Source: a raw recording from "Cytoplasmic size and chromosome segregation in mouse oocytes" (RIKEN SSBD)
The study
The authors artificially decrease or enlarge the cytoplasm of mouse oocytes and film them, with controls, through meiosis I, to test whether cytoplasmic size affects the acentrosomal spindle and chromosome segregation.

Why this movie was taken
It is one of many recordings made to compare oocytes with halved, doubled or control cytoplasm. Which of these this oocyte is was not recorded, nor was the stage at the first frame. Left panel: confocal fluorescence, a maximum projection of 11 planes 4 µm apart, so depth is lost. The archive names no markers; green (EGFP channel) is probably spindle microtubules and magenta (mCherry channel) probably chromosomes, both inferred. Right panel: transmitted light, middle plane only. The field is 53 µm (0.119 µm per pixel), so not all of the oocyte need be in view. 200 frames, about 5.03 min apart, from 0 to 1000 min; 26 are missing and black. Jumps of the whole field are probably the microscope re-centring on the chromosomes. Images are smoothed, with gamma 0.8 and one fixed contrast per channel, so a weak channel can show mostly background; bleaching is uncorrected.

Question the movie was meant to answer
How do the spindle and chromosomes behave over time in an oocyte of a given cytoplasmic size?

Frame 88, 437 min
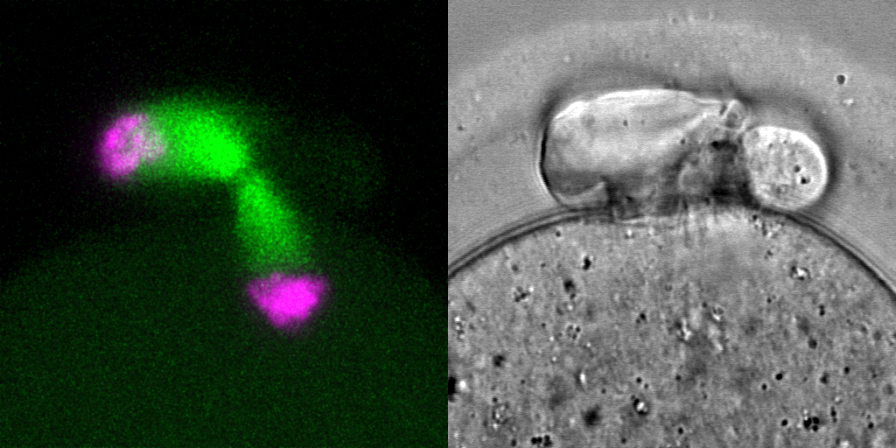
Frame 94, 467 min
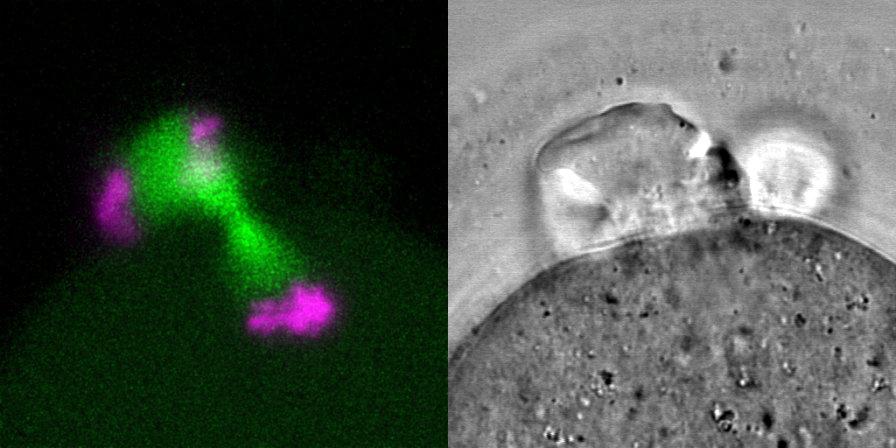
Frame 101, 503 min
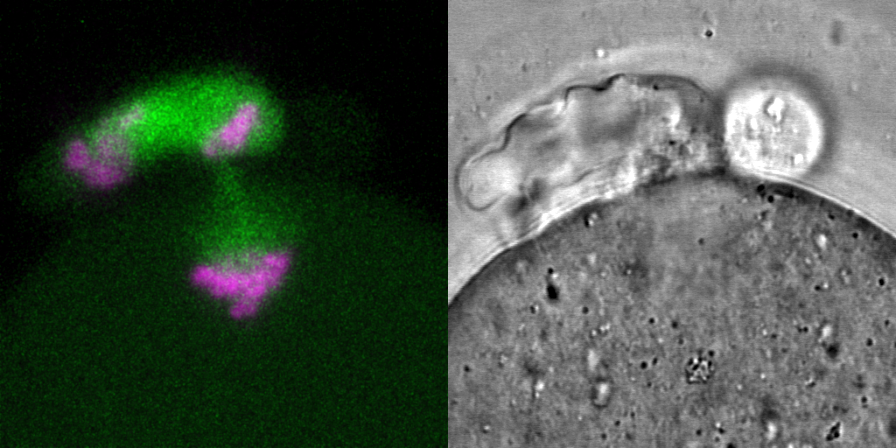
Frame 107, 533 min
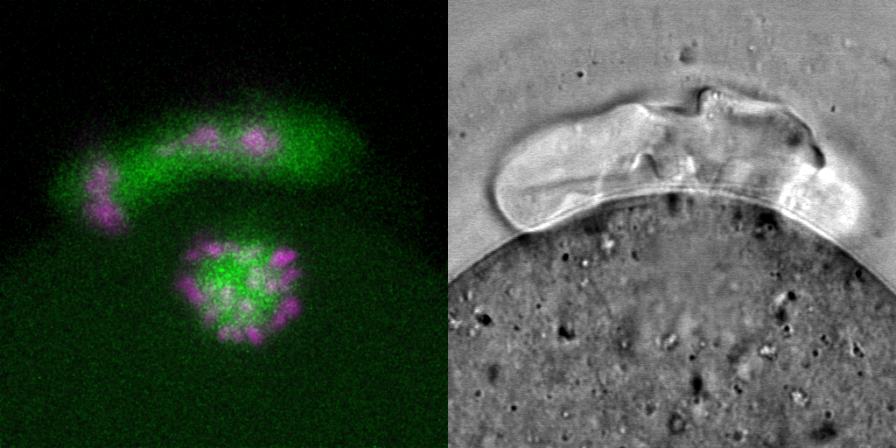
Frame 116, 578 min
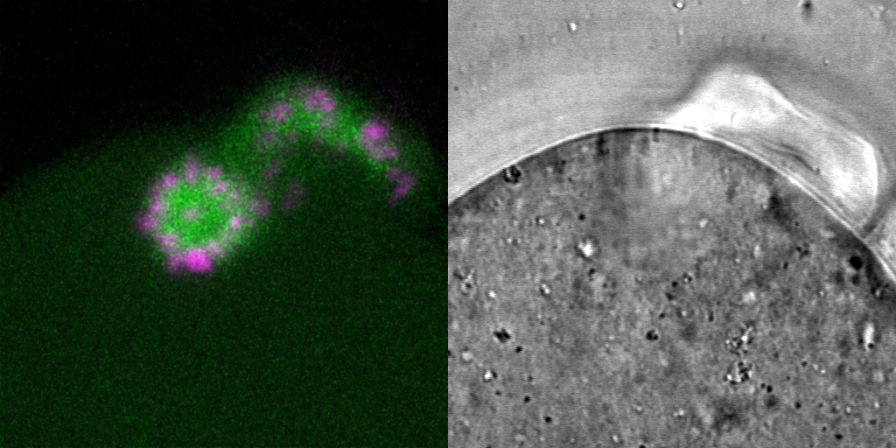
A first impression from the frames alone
The polar body may run its own meiotic cycle and leave M phase while the oocyte stays arrested-looking. Seen: the polar body's microtubule marker is bright at 437-503 min and dim and diffuse at 533-578 min. It is bright again at 940-1000 min as a rod-like band with a flat chromatin cap across one end and a dense mass toward the other. Bleaching cannot explain a rise. Meanwhile the chromosomes scatter into several groups (533-578 min), are later mostly in two masses, and then round up. The oocyte's own spindle shows no sister separation up to 945 min. Inference: a second M-phase-like state may have been followed by an anaphase/telophase-like exit, as if the small compartment did not hold the meiosis II arrest. If the marker is a MAP whose microtubule binding falls when CDK1 phosphorylates it, its brightness could partly follow CDK1 activity. The notes favour degeneration, and concentrated marker in shrunken cytoplasm would also look bright. The decisive interval, about 588-935 min, is out of view.

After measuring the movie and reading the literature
Polar body brightens late, but so does everything
In one mouse oocyte recording the discarded first polar body looks brighter at the end and its chromosomes clump into balls, but most of the brightening is shared by the oocyte, so the film does not show that the polar body left its cell cycle on its own; what happened in the five hours when it was out of view is unknown.

The tests that the claim needs - CDK1 activity, sister kinetochores, a re-formed nuclear envelope, a death marker - cannot be run on this film, and the decisive five hours are out of view. The reading rests on one polar body (PB).

A mouse oocyte discards half its chromosomes in a first PB, then waits in meiosis II. The first reader proposed that this PB ran its own cycle and left M phase early.

The early part is sound. At the end of meiosis I the marker brightens in the dividing spindle. In the PB it then dims between about 480 and 525 min, while the oocyte rebuilds its spindle, and scattered condensed chromosomes fill the PB. Condensed chromosomes are also kept for hours in PBs of all three other movies. That suggests a meiosis II-like state entered with the oocyte, not a separate cycle.

The late rise is real on screen, about 1.5-fold at a fixed threshold. But oocyte cytoplasm and PB chromatin also brightened, by 1.25-1.4-fold, partly in steps when the field re-centred. What remains is about 1.05-1.25-fold, small beside the near-doubling at anaphase I. In L3 the marker also rises late (53 to 78) while the PB's chromosomes stay separate. So brightening alone does not report exit. I first thought that the PB shrank; that was a threshold effect, and I withdraw it.

Shape does not decide either. The chromatin cap on a rod looks like telophase, and the band narrows, but at the large chromatin mass. The masses are unequal, about 200:340. The PB's chromosomes had already formed two near-equal groups at 467-482 min, before the dimming, so two masses need no second anaphase. From 940 to 1000 min the large mass loses about 30% of its area at constant signal and becomes a ball. No other PB measured does this. Degeneration, the usual fate (PMC3179692), fits best but is untested; disordered arrest and genuine exit remain possible.

Against my reading, one of five PBs, in L26, stretches its chromosomes from 3.0 to 6.5 µm spread over the last hour, with a central gap and a constricting cell. Its mean marker does not rise, and the file ends before two sets form. It is the better lead for PB division than the event reported.

A maximum projection hides depth, so content and volume are unknown, and focus or re-centring could produce part of the rise. The source abstract is about meiosis I; the paper was not available. Enlarged polar bodies holding a meiosis II state are known (PMC4074394).

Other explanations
1. PB escaped meiosis II arrest and underwent an anaphase/telophase-like exit in the gap; about 15%.
FOR: cap at the end of a rod; narrowing of the band; net marker rise of up to 1.25x; the oocyte spindle's brightest 300 px fell meanwhile (177 to about 130); in another movie, L26, a PB stretches its chromosomes.
AGAINST: narrowing lies at the large mass; masses unequal; anaphase I brightened the spindle 1.7-1.9x (floor), far more than the net rise; in L3 the marker rises 53 to 78 with individual chromosomes still separate, so a rise does not mark exit.

2. PB still in a disorganised M-phase arrest: mass inside the band and bodies at both ends, as in the upper PB of L26 (plate plus two polar chromosomes); about 25%.
FOR: band continues past the mass. AGAINST: chromatin becoming smooth balls.

3. Display, focus or projection effect alone; about 10%. FOR: oocyte cytoplasm, PB chromatin and PB marker all rise, partly stepwise with re-centring. AGAINST: dark outside level stays 0.1-0.4, and shape change is not a scaling effect. Bleaching cannot give a rise.

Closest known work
Nearest opened: PMC4074394 (passages): DMSO produces mouse MII oocytes with large polar bodies and '2-cell-like MII' pairs, and after sperm injection each half extrudes a second polar body. Same: the polar-body-side product can hold a meiosis II-like state. Differs: enlarged, sperm-activated, no spontaneous exit. What is left as new: only a time course in 1 small PB, without a proven exit.

PMC3179692 (passages opened): polar bodies described as designed for apoptosis or destined for degeneration; no time course in the passages read.

PMC7253481 (passages opened): EGFP-Map4 and H2B-mCherry in mouse oocytes with MII spindle re-formation after anaphase I; supports but does not prove the marker identity here.

PMC6168559 (passages opened): Cdk1 inactivation and PB protrusion in meiosis I; no later PB state in the passages.

PMC11811201 (abstract only): Emi2 mediates vertebrate MII arrest.

Ten title/abstract searches found no report of spontaneous MII exit in a mouse first PB; weak evidence of absence.

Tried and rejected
- Shrinkage of the PB as cause of the brightness: withdrawn. It came from an adaptive threshold; at fixed thresholds area is flat or larger.
- 'No pinch': withdrawn. The late band narrows at the large mass; the control (f86-97) shows a clear dip, so the profile does not separate the readings on its own.
- Equal late chromatin partition: fails, though one mass is clipped.
- Timing the transition: not possible; edge signal only at f118-119 and f181-187.
- Counting PB chromosomes: unreliable in projection.
- Tests the exit claim needs but that cannot be run here: CDK1 or cyclin B activity, kinetochore counts of sisters, nuclear envelope re-formation, cell-death reporter, 3D volume.
- L26 as a proven PB division: not accepted.

